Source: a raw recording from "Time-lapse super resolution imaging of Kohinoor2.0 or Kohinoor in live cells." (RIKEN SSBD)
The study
The authors image live cells expressing the photoswitchable green fluorescent protein Kohinoor or its engineered variant Kohinoor2.0, using SPoD-OnSPAN, a super-resolution method based on polarization-modulated light at low intensity (about 1 W/cm2).

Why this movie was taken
It is one of eight short actin series comparing the two proteins, four cells each, chosen for similar mCherry expression. This live COS7 cell expresses mCherry-P2A-LifeAct-Kohinoor2.0. Greyscale is reconstructed LifeAct-Kohinoor2.0 fluorescence, marking actin filaments; mCherry is not shown. No drug or stimulus is recorded. Light at 488 nm excites and switches the protein on; 405 nm switches it off. Each image was computed from 18 exposures taken in 6 s. The cell was imaged every 3 min, but only five frames are shown, inferred to be at 0, 1, 2, 3 and 4 h; the file has no acquisition times. The single panel is 10.2 µm wide (0.02 µm per pixel), part of a cell. Single filaments cannot be reliably followed between frames. Contrast is fixed (gamma 0.55) and shared by all eight cells. There is no bleach or drift correction, so brightness changes may reflect bleaching or focus as well as actin.

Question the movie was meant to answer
How do the reconstructed actin signal and its visible structure compare across hours of repeated imaging with Kohinoor2.0?

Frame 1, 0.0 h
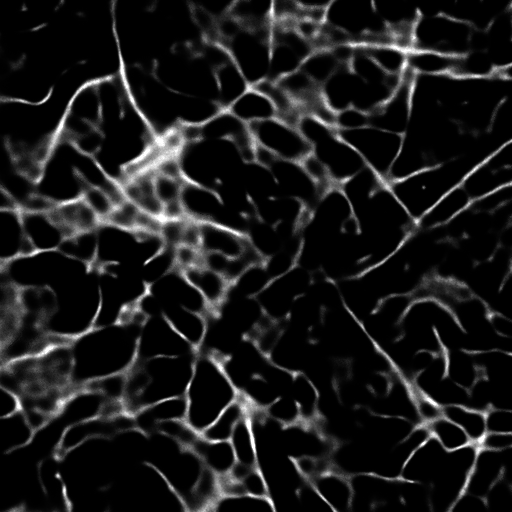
The actin cytoskeleton of a COS7 cell forms an interconnected web here, sampled over about 10 µm. Actin filaments normally grow by adding monomers, mostly at their barbed ends, and are cut and disassembled by proteins such as cofilin. Crosslinkers and myosin II gather them into bundles and meshes, so in other cells cortical actin turns over within seconds to minutes. LifeAct, a short peptide, binds filaments weakly and exchanges rapidly with a cytosolic pool; it therefore reports where filaments are, not how fast each one turns over. Its Kohinoor2.0 tag is switched on and excited by 488 nm light and off by 405 nm, and the series asks whether it can keep reporting actin through hours of such cycles.

At the start, the reporter gives strong, finely structured signal. Long, straight or gently curved strands, probably bundles, meet at bright junctions where filaments likely overlap or are crosslinked. Between them lie denser patches of small-holed mesh and open gaps, many just over a micrometre wide and the largest about 2 µm. Those gaps need not lack actin, since the reconstruction can suppress faint or diffuse signal. Some straight strands may be under myosin tension, but one frame cannot show that. This is the baseline for later brightness and architecture.

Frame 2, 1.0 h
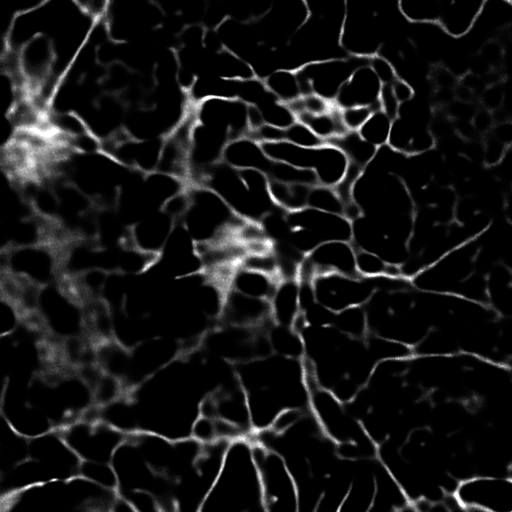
The actin network has been rebuilt or replaced within this field: none of the long bundles or bright junctions from the start can be matched with confidence, and the two networks overlap no better than unrelated cells would. That fits the rapid turnover known in other cells, since an hour allows many rounds of filament assembly, severing and re-crosslinking. Cell movement, drift or a focus change could also have brought different actin into view, and the hour-long gap hides the steps.

The architecture is now more uneven. One side has lost the long strands that crossed it and over 40% of its signal, while the open middle of the field has gained a dense patch whose filaments are not resolved. Actin also forms a cluster of rounded, closed meshes and a star-like node with strands radiating from it. Local Arp2/3-driven branching could produce the node, as it does for actin stars and asters in HeLa cells, largely without myosin (PMC5316839); myosin II pulling filaments together is an alternative, and out-of-focus actin could blur the patches.

Total reporter signal is about a fifth lower, but LifeAct-Kohinoor2.0 still outlines thin strands at broadly similar brightness after about 20 imaging rounds, so enough switchable reporter remains to reveal fine structure. Fresh synthesis may contribute.

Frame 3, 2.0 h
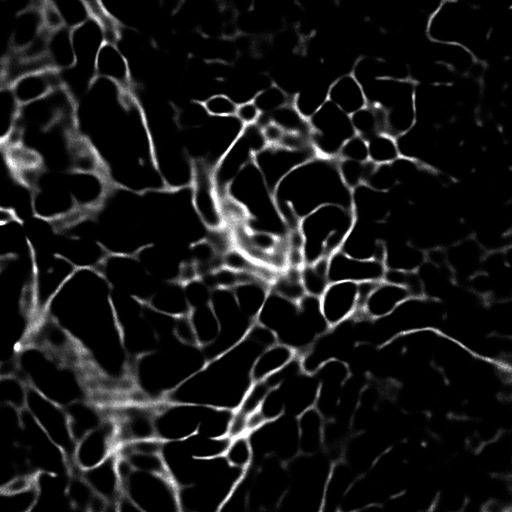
The actin network has turned over heavily again, with only loose regional continuity: its overlap with the previous hour is barely above chance. Rounded closed meshes still cluster in the same part of the cell, next to a persistently sparse region. The star-like node has lost its radiating arms, but a bright cluster of converging strands occupies the same site to within about 0.3 µm, so a junction may have been maintained there while its strands were replaced. The brightest unresolved patch has given way to open loops and separate strands. These links suggest local remodelling rather than a completely new field of view, although modest drift or a focus change could still contribute.

The central dense patch has strengthened by about half and now contains a thick, curved band where several strands converge. Crosslinking and myosin II contraction could gather filaments this way, but neither is visible here. The patches may also look sharper simply because they are better focused.

LifeAct-Kohinoor2.0 remains bright enough to resolve thin strands and small meshes after about 40 imaging rounds, and its total signal is slightly above that of an hour ago. Actin remodelling therefore continues to be reported, though newly made reporter may offset bleaching.

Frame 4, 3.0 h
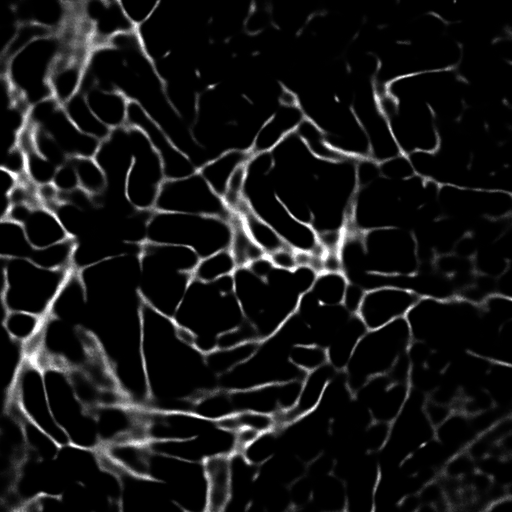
The actin web keeps remodelling, and its central part opens out. The thick curved band and blurred patch have given way to a narrower, oblique band, and signal there falls by about 30%. The band runs into a chain of small meshes, with strands radiating from it around wider gaps. Filaments were probably severed and re-bundled there, perhaps with myosin II drawing strands into the band, though a focus change could also make the patch look thinner. The neighbouring cluster of rounded meshes has largely been replaced by longer strands and bigger openings.

Around these changes the network now clearly overlaps its layout of an hour ago, with almost no net shift of the field, so the change is local remodelling rather than drift. On the denser side, a bright node at the end of a long bundle lies within about half a micrometre of its earlier position, and a pair of parallel strands below the centre keeps its course. Crosslinking or adhesion anchoring could maintain such sites while their filaments exchange.

LifeAct-Kohinoor2.0 still resolves thin strands at similar brightness after about 60 rounds.

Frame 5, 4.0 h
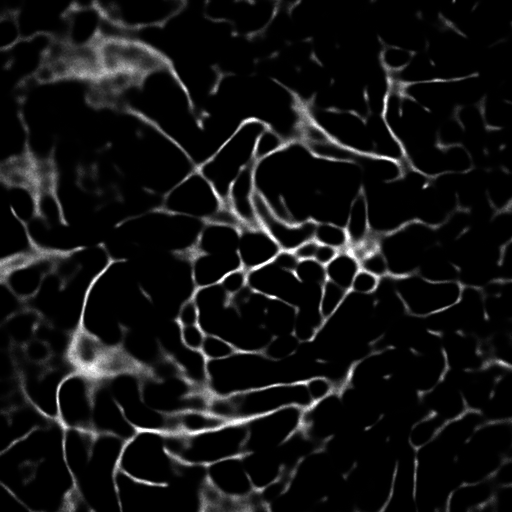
The actin web now remodels unevenly: one side is displaced or replaced while the central scaffold partly holds. A crossing of strands, the chain of small meshes and a star-like node in the sparser region beyond all have close counterparts within a few tenths of a micrometre of their earlier positions, and the long parallel strands below the centre also persist. Crosslinkers and membrane or adhesion anchors probably preserve such junctions while filaments exchange, and this argues against large drift. New small, closed loops extend the central meshwork, consistent with local re-bundling.

On the denser side, much of the looped mesh has given way to diffuse patches, and signal falls by about 40%. The bundle and bright node there have a look-alike about 1 µm nearer the centre: a short branch, a curved strand, a bright patch and a strand leaving it. They were probably carried inward together while the centre stayed put; in NRK cells small actin nodes move along the meshwork with the help of myosin II (PMC5708734). Disassembly and regrowth, or local defocus, could also explain it.

Total LifeAct-Kohinoor2.0 signal is a fifth lower than an hour ago and about two-thirds of the start after about 80 rounds, yet the remaining strands are as bright as at 0 h. The loss therefore comes mainly from less actin being resolved, rather than uniform dimming of the reporter, though fresh synthesis may help.

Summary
The actin cytoskeleton in this part of a COS7 cell is a web of strands, probably bundles, joined at nodes and closed meshes. In other cells, assembly, severing, crosslinking and myosin II pulling continually rebuild such webs. LifeAct-Kohinoor2.0 shows where filaments are but not those forces or their turnover rates. At 0 h, long strands crossed the field between mesh patches and gaps. By 1 h no structure could be matched with confidence; one side had become sparse and stayed so, while a central dense patch, rounded meshes and a star-like node were present. By 2 h the node had lost its arms, but converging strands occupied its site; rounded meshes lay in roughly the same region, and a thick curved band ran through the centre. By 3 h the centre had opened around a narrower band and a chain of small meshes, while a node, bundle and parallel strands nearby kept their places. At 4 h much of the central scaffold was still recognisable, with added loops, while the denser side thinned and its bundle and node had probably moved about 1 µm inward. Local remodelling fits 2–4 h best; drift or focus may contribute, especially from 0 to 1 h.

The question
Partly. LifeAct-Kohinoor2.0 reports fine actin structure in all five frames, and thin strands and small closed meshes are as readily seen at 4 h as at 0 h, after about 80 inferred rounds. With the display gamma undone, total signal goes 100, 79, 89, 85 and 68% of the start, so the fall is uneven. The strands that remain at 4 h are as bright as at 0 h, and less strand length is resolved, so the loss reflects changed or out-of-focus actin more than uniformly failing reporter. New protein may still replace bleached molecules. The three sister Kohinoor2.0 cells end at about 132, 117 and 64% of their start, so one cell's trend is not the protein's. Two Kohinoor cells checked start at roughly a third of the mean Kohinoor2.0 signal and end at about 78 and 45%. That favours Kohinoor2.0 for brightness, but cells vary too much to rank retention.

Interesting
1. The actin layout seems to persist better later: 0 to 1 h matches no better than unrelated cells, 1 to 2 h barely, and 2 to 3 and 3 to 4 h clearly. The cortex may be settling, or light may be stabilising filaments, or LifeAct, which competes with cofilin for filaments (PMC7717565), may be doing so; early drift could mimic this. Confidence is low to moderate: one sister Kohinoor2.0 cell shows a clear rise, one a slight rise and one none. Test with frame correlation at 3-min intervals, fiducials, and altered light dose or LifeAct level.

2. Actin often forms rounded loops, mostly 0.2–0.7 µm across inside (1, 2 and 4 h). They could surround membrane structures or be bundles bent and joined by crosslinkers; reconstruction might also round them. The loops are clear, their meaning uncertain. Test with membrane and myosin II markers and correlative electron microscopy.

3. The sparse side contains faint, fine polygonal mesh at 1–3 h, possibly thin cortical actin beneath the bundle-rich web. Confidence is low, since noise could produce it. Test with phalloidin STORM, raw-exposure checks and Arp2/3 or formin inhibition.

